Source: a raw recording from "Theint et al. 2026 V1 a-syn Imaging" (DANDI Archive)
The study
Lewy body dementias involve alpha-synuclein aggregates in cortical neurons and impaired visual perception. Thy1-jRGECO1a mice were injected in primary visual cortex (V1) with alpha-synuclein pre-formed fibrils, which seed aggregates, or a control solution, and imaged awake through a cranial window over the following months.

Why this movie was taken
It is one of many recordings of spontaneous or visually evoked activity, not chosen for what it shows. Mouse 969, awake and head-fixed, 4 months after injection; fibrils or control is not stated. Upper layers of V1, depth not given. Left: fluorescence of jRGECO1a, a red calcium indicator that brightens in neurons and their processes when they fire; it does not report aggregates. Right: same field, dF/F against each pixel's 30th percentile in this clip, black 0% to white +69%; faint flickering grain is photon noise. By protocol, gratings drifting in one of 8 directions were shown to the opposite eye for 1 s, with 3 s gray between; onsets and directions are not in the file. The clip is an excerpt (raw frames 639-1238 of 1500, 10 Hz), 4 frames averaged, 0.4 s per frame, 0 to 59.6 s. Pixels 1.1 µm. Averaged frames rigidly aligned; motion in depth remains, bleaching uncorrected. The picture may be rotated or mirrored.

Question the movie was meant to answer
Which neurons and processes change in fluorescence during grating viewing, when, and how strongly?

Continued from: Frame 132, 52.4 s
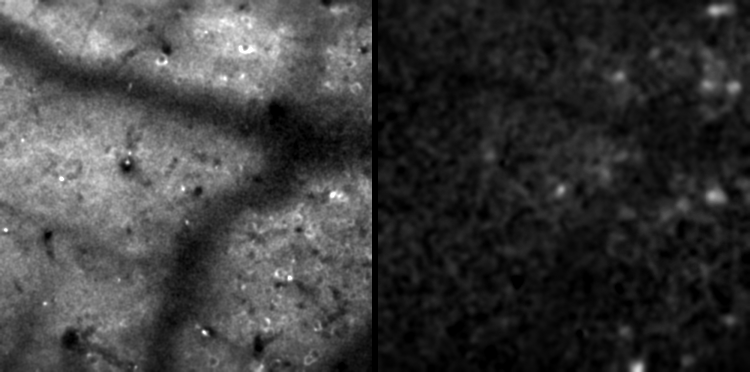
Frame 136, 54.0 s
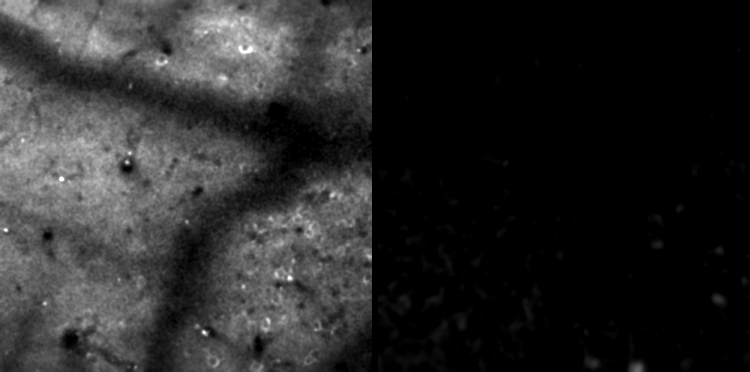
V1 lets its sparse firing die away, and most of the patch then falls below baseline. Across the main vessel, one soma brightens at 52.8 s while its close neighbour fades. It is still bright at 53.2 s and gone by 53.6 s, consistent with a short burst followed by clearance. The soma at the field-edge end of the cluster's vessel-side margin fades over the same period, and a soma deeper in the cluster is briefly bright at 53.2 s.

The border soma on the lower-branch side, saturated at 52.0 s, is weak at 53.2 s but saturates again at 53.6 s with faint strands beside it, suggesting a second burst, perhaps reaching its dendrites. Another patch near the vessel-side margin also brightens with a short process, then nearly disappears.

At 54.0 s the vessel darkens along with the tissue, by about 5%, while steady specks stay as bright and cluster rings look clearer. The drop is therefore in diffuse light rather than laser power or focus, and it follows the last rise as earlier drops did. The border soma and a few cluster cells remain above baseline despite it, so they are probably still spiking or clearing calcium.

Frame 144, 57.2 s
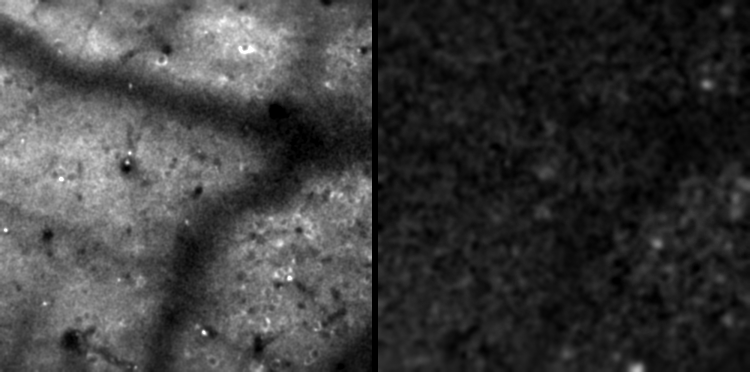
V1 moves firing from one brief cluster burst to a sustained group of neurons across the main vessel, while diffuse fluorescence rises weakly twice. At 54.4 s a single ring-shaped soma at the cluster's vessel-side margin, active near 48 and 52.4 s, brightens strongly over near silence, just short of the display limit, and it has largely faded by 55.2 s, as expected of a short burst.

Several neurons across the main vessel near the field's edge then light up at different times. One is brightest at 54.8 s and fades through 56.0 s; another peaks by 55.6 s and is still active at 57.2 s after most of the others fade, so it probably keeps spiking. The border soma on the lower-branch side flickers from 54.8 s, intensifies to roughly twice its baseline at 56.0 s with a short adjoining process, then dims slowly.

Diffuse fluorescence is slightly raised at 55.6 s, lower at 56.0 s and raised again from 56.8 s, too soon for separate gratings. The second, stronger rise reaches 5-11% at 57.2 s across the field, vessels included, and falls where the 4 s rhythm predicts. Steady specks keep their contrast, so it need not be focal.

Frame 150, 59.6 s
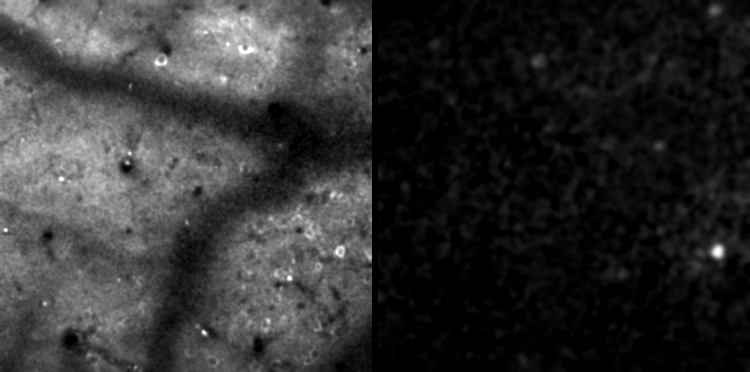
V1's diffuse rise collapses, and the ring cluster then fires through a few neurons in turn, ending with one strong burst. At 57.6 s fluorescence is still raised, a soma across the main vessel is briefly active and the border soma fades. A patch in the tissue between the main vessel and lower branch outlasts the collapse to 58.0 s, suggesting later spiking or slow clearance. Most of the field, vessel included, is then a few percent below baseline, as after earlier rises; steady specks do not dim, so the drop is in diffuse light.

Two cluster somata emerge at 58.4 s; the upper dims by 58.8 s while the lower holds its level, and both have nearly faded by 59.2 s, consistent with staggered short bursts. At 59.6 s a different ring-shaped soma, the one that saturated at 43.2-43.6 s, jumps from near baseline to saturation. Its neighbours barely change, so refocusing is unlikely.

The clip thus ends in sparse, cell-specific firing over weak neuropil. This last burst comes 2.4 s after the 57.2 s peak, between the field-wide rises that probably mark gratings, so it is more likely spontaneous than visually driven.

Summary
Upper-layer V1 alternates between sparse firing and brief shared activity. Spikes admit calcium, jRGECO1a brightens in somata and processes, and the signal fades as calcium clears; neuropil sums many dendrites and axons.

Beneath the irregular firing runs a regular 4.0 s rhythm. The whole field peaked near 1.2, 5.2, 9.2, 13.2, 17.2, 21.2 and 25.2 s and, within 0.8 s of that timing, in every later cycle to 57.2 s, usually by 5-11%, and then generally dropped to or below baseline within about a second. Two larger waves, at about 4-6 s and 36.4-37.6 s, began early for this rhythm and coincided with probable depth shifts. Rises at 18.8-19.2 and 44.0 s fell between its peaks. The ring cluster also fired locally, at 12.8 s and, strongly, at 28.0 s.

Between the peaks, small and changing sets of neurons fired in staggered bursts: one dominant soma at 20.4 s, a soma with its processes at 38.8 s, an edge soma at 35.6-37.6 and 42.4-45.2 s, a border soma repeatedly from 48.8 to 57.2 s. Near-silence at 46.0 s was probably deepened by defocus. No lasting change in activity was evident.

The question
Partly answered. Onsets are not in the file, but the rhythm matches the 4 s grating cycle. The same 0.25 Hz rhythm appears in four other grating recordings and not in a black-screen recording, so gratings probably ran from about 0.8 to before 2.0 s of each cycle. The field-wide part is proportionally as large over the vessels, so it mixes neuropil with scattered light and possibly screen light.

Single neurons are better evidence because they exceed their surroundings. A neuron at the cluster's outer edge (9.2-9.6, 25.6, 37.2-37.6, 41.2-41.6, 49.6 s) and one across the main vessel (21.2, 37.2-37.6, 40.8-41.2 s) fired mainly in this window, in 9 and 11 of 15 cycles, reaching about 90% above baseline. About 17 of 54 active sites kept to the cycle, against about 3 expected by chance and 1 of 33 in the black-screen recording. The bursts at 20.4, 28.0, 38.8, 54.4 and 59.6 s fell outside it and were probably spontaneous. Directions are unknown, so tuning cannot be established. Focus changes weaken amplitudes around 5.2, 36.4-37.2 and 46.0 s.

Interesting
1. The ring cluster can co-activate with little neuropil response across the main vessel (12.8, 28.0 s). This could mean shared local input or recurrent connections. I am moderately sure of the local co-activity and unsure of its cause; vessel shadowing and denser labelling may contribute. Test: compare noise correlations with distance over many trials, after motion and neuropil correction.

2. Broad waves coincided with probable depth shifts (5.2, 36.4 s). Running or arousal could both move the brain and raise V1 firing, or refocusing could mimic part of the wave. Confidence is low to moderate. Test: record running and pupil size, and add a static structural fluorophore or fast volumetric imaging.

3. The field, vessel included, dimmed soon after most of the 4 s peaks (18.4, 26.0, 38.4, 54.0 s), yet steady specks kept their brightness. That argues against laser drift, defocus or simple absorption by blood, each of which should dim specks too, and for a fall in diffuse light: suppressed neuropil after the grating, or a change in screen light leaking in, a known hazard (PMC12119086). The dimming is secure; its cause is open. Test: repeat with the laser off, and with the screen shielded.

